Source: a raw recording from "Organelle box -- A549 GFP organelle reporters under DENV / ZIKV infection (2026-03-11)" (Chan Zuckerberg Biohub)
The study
Live A549 human lung adenocarcinoma cells, each well carrying one of six GFP-tagged organelle markers, were imaged in 3D every 6 h on a spinning-disk confocal, either uninfected (two replicate wells), dengue-infected or Zika-infected.

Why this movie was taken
It is one uninfected control field (well B5) from a systematic collection, made for comparison with infected wells carrying the same marker; it was not chosen for what it shows. Two grey panels show one field. Left: GFP-tagged EDC4, a marker for P-bodies, as a maximum projection that may not span the full cell depth, reduced in size and shown at gamma 0.7 with fixed contrast; the brightest parts can saturate. Right: label-free phase, reconstructed from brightfield, one plane. Scale 0.353 µm per pixel. There are only 4 frames, at 0, 6, 12 and 18 h after the first; cells can move, divide or detach unseen between them. No virus was added to this well, and no channel reports infection. Bleaching, drift and focus were not corrected. Fields of one well may overlap.

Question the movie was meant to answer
In uninfected cells, how do the EDC4 signal and its distribution, and the cells' number, shape and arrangement, compare across 18 h, as a reference for infected wells?

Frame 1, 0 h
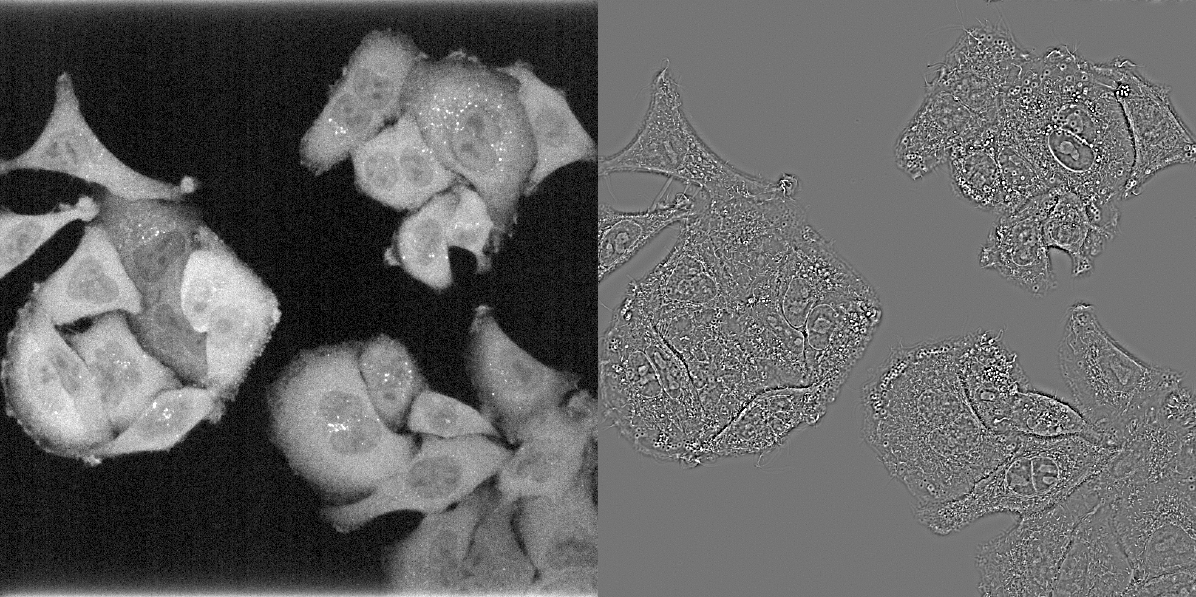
These A549 lung epithelial cells carry GFP-tagged EDC4, a scaffold that links the decapping enzyme DCP2 to its activator DCP1. In human cells EDC4 concentrates with DDX6, XRN1 and translationally repressed mRNA in P-bodies, condensates that exchange components with the cytosol and grow or shrink with the supply of untranslated mRNA. Other work reports fewer P-bodies during flavivirus infection, and viral RNA that stalls XRN1; this uninfected well shows how much the marker varies without virus.

At the start, most EDC4 is spread through the cytoplasm, with small puncta, presumably P-bodies, on top. Nuclei are somewhat dimmer, with darker patches that are probably nucleoli; some nuclear signal may be cytoplasm projected over them. Cells already differ widely: one large cell scatters many puncta, another gathers them beside its nucleus, and some of the brightest cells show few. Total EDC4 therefore does not predict puncta, although a bright diffuse pool could hide small ones. Cell-cycle stage or unequal tag expression could contribute.

The cells are spread and attached in islands separated by bare substrate, with ruffled or spiky free edges and tapered protrusions. Several appear to hold paired nuclei, suggesting recent division or binucleation. No clearly rounded mitotic cell is visible, and there is room to spread and proliferate.

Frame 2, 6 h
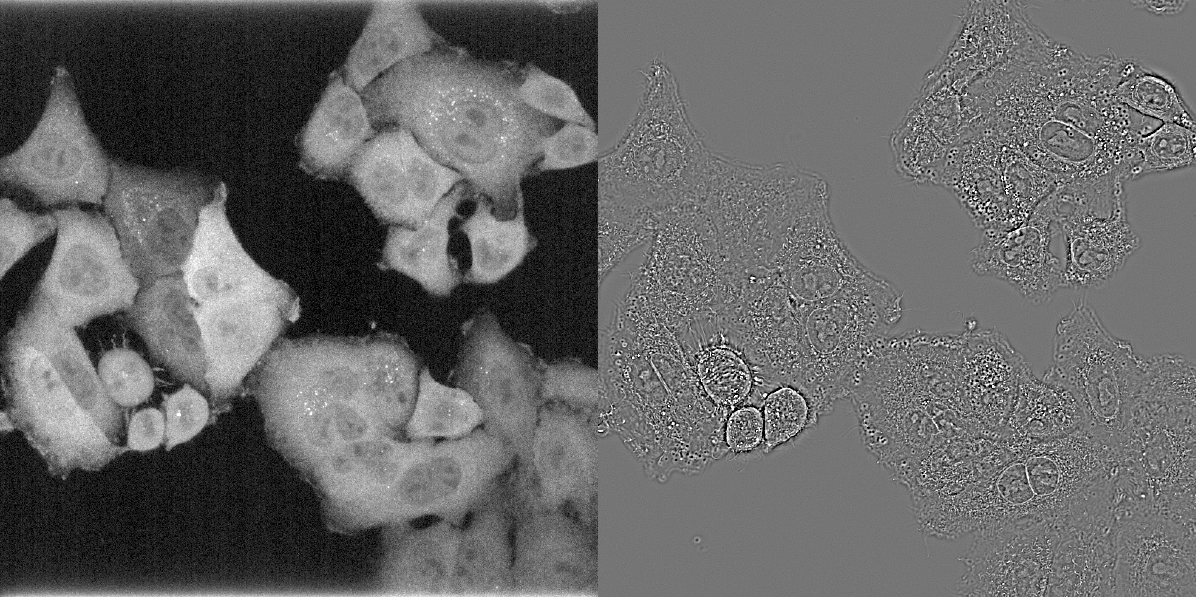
The epithelium is proliferating and rearranging. In the left island, a spread, puncta-bearing cell has rounded up, leaving thin retraction fibres on the bare substrate. This suggests mitotic entry, though a detaching cell could look similar. Two small, compact cells beside it replace one elongated cell and are probably its daughters, as are two at the edge of the upper-right island. The divisions fell between frames. P-bodies disassemble before mitosis and re-form from late cytokinesis [PMC3534667]; the rounded cell's puncta have almost gone, which fits, and one presumed daughter has a bright focus while its sister shows little.

P-bodies have also thinned outside these cells. The large upper cell keeps many, but only about half its 0 h count. In the large lower cell, the compact mass between two nuclei has become a looser cluster beside three, with another lobed nucleus just below. An abnormal division of this binucleate cell could explain that; fusion or a neighbour moving in could too. Its border with the adjacent puncta-bearing cell has disappeared.

The upper cell's two nuclei show no border, favouring binucleation, but a faint line runs part-way between its neighbour's pair. A third pair has probably separated as two cells, so paired nuclei alone are weak evidence. The left and lower islands have spread into near contact.

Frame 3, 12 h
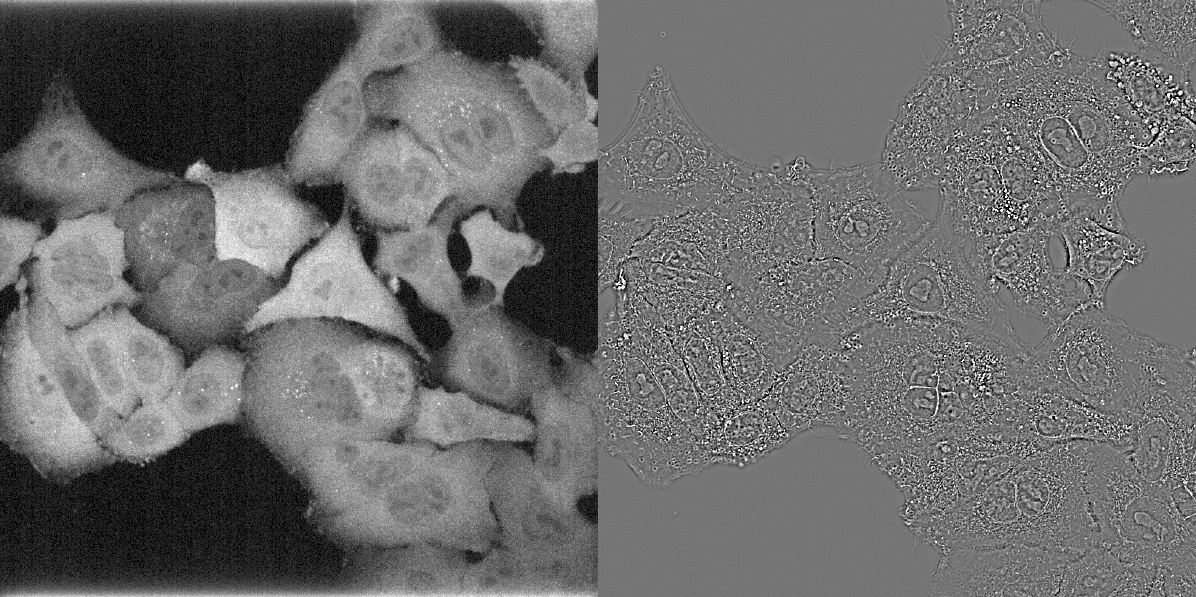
The epithelium is closing its gaps. The rounded cell of the left island has given way to a flattened region with two nuclei side by side, which favours mitosis over detachment. The division fell between frames. In phase a dark line like other cell borders lies between the nuclei, so cytokinesis probably completed, although EDC4 shows no gap there. The two presumed daughters beside it have flattened and spread. Each now carries several puncta, including the sister that showed little before, consistent with P-bodies re-forming in G1 as translation and mRNA supply recover.

The two brightest cells have pulled apart, and one has spread into a triangle between the left, lower and upper-right islands, so little open space remains between them. Both still show few puncta, while the large upper cell holds roughly its 6 h number and the large lower cell keeps its cluster. This contrast now spans 12 h without virus, arguing for a lasting cell-specific state or tag level.

The large lower cell now has at least three nuclei pressed together, so its multinucleate state has lasted 6 h. The puncta-bearing cell overlapping it since 6 h has a rounder, brighter outline. In the upper cell's neighbour, EDC4 level changes abruptly between the two nuclei, so they may belong to two adjoining cells.

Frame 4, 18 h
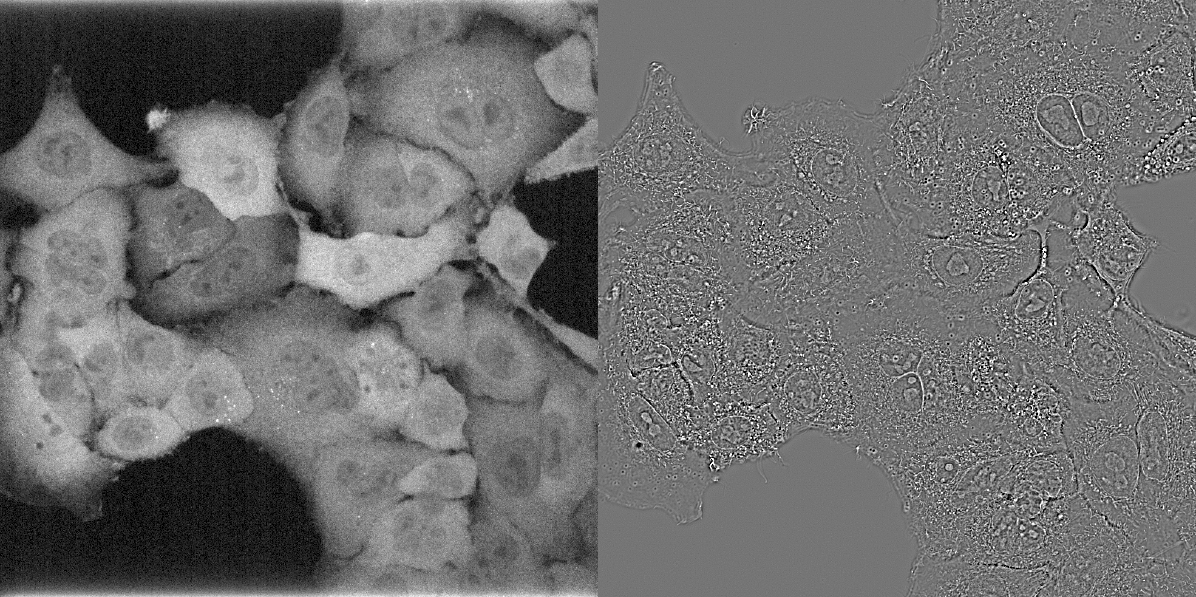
The epithelium is joining into a nearly continuous sheet. The triangular bright cell has elongated and reached across to the upper-right island, filling most of the gap between islands; the left and lower islands now meet broadly. Probably each cell spreads into free space until neighbours stop it, though bare substrate remains above and below.

P-bodies are at their sparsest across the field. The large upper cell keeps a cluster beside its paired nuclei but has lost most of its scattered puncta since 12 h, and the large lower cell's puncta also look sparser. Diffuse EDC4 has dimmed too little for fading alone to explain this, though thinner, spread cells or a changed focal position could hide small P-bodies; a reduced supply of untranslated mRNA is possible but unmeasured. The loss is uneven: one of the left-island daughters keeps bright puncta. The two brightest cells still show few, so that contrast lasts 18 h.

A thin gap now separates the rounded cell's two presumed daughters along part of their border, supporting completed cytokinesis. The upper cell's nuclei remain together without a border, further favouring binucleation, while its neighbour's pair lies across a sharp edge. The large lower cell still has three packed nuclei. Small compact cells lie in the lower island where an elongated cell was; they may be daughters, but migration is possible. The rounder, puncta-bearing cell persists, with no sign of detaching.

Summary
EDC4 helps activate mRNA decapping and exchanges between the cytosol and P-bodies, condensates thought to follow the supply of untranslated mRNA. Throughout these 18 h most EDC4 stayed diffuse in the cytoplasm, and puncta, presumably P-bodies, were conspicuous in only some cells. They thinned across the field, from about 5 to 1.5 detectable puncta per 1000 µm² of cell area. The large upper cell lost about half by 6 h and most of the rest after 12 h. The two brightest cells showed few at every time.

Meanwhile the epithelium grew and closed its gaps, covering about half the field at 0 h and three quarters at 18 h. At 6 h one cell had rounded up with almost no puncta, and compact pairs suggested recent divisions. By 12 h two nuclei lay where the rounded cell had been, favouring mitosis, and the compact pair beside it had spread and carried puncta, consistent with P-bodies re-forming after division [PMC3534667]. Separate islands became a nearly continuous sheet with open space above and below.

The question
The movie answers it partly. All four frames show EDC4 as mainly diffuse with uneven puncta, and puncta declined without virus, so neither few puncta nor a falling count by itself indicates a viral effect. Three other uninfected fields, from this well and another, also lost puncta per cell area, mostly by 6 or 12 h; infected wells therefore need time-matched controls. Typical diffuse EDC4 dimmed by about 15%, too little to explain the loss alone, and remaining puncta were not visibly broader; spreading, focal position or mRNA supply could contribute. Arrangement is clearer: separate islands became a joined sheet, most cells stayed flat and attached, and compact pairs support proliferation. Edge crossings make net cell number uncertain. A few fields every 6 h cannot define the normal range; replicate wells with per-cell measurements are needed.

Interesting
1. Tag level and puncta are uncoupled. A dim cell in the left island carries puncta while its brightest neighbours show few, through 12 h and less clearly at 18 h; another field of this well has two dim cells full of bright puncta throughout. Excess tagged EDC4 might stay soluble, or mRNA supply might set condensation. The contrast is fairly certain, but diffuse glare could hide puncta. Test with DDX6 or DCP1A staining and single-slice counts.

2. Nuclear number differs between cells. The upper large cell keeps two nuclei without a border, so binucleation is likely. Its neighbour's pair lies across a sharp EDC4 edge by 12 h and may be two cells. The large lower cell has two nuclei at 0 h but three from 6 h, perhaps through abnormal division or fusion; its P-body mass loosened in the same interval. Test with membrane and DNA dyes and imaging every few minutes.

3. A puncta-bearing cell with a clear border at 0 h overlaps the large lower cell from 6 h and looks rounder at 12 and 18 h. It could be lying on top or have been engulfed (entosis); I am unsure which. The original 3D stacks with a membrane dye, and LAMP1 to mark an enclosing vacuole, would distinguish these.

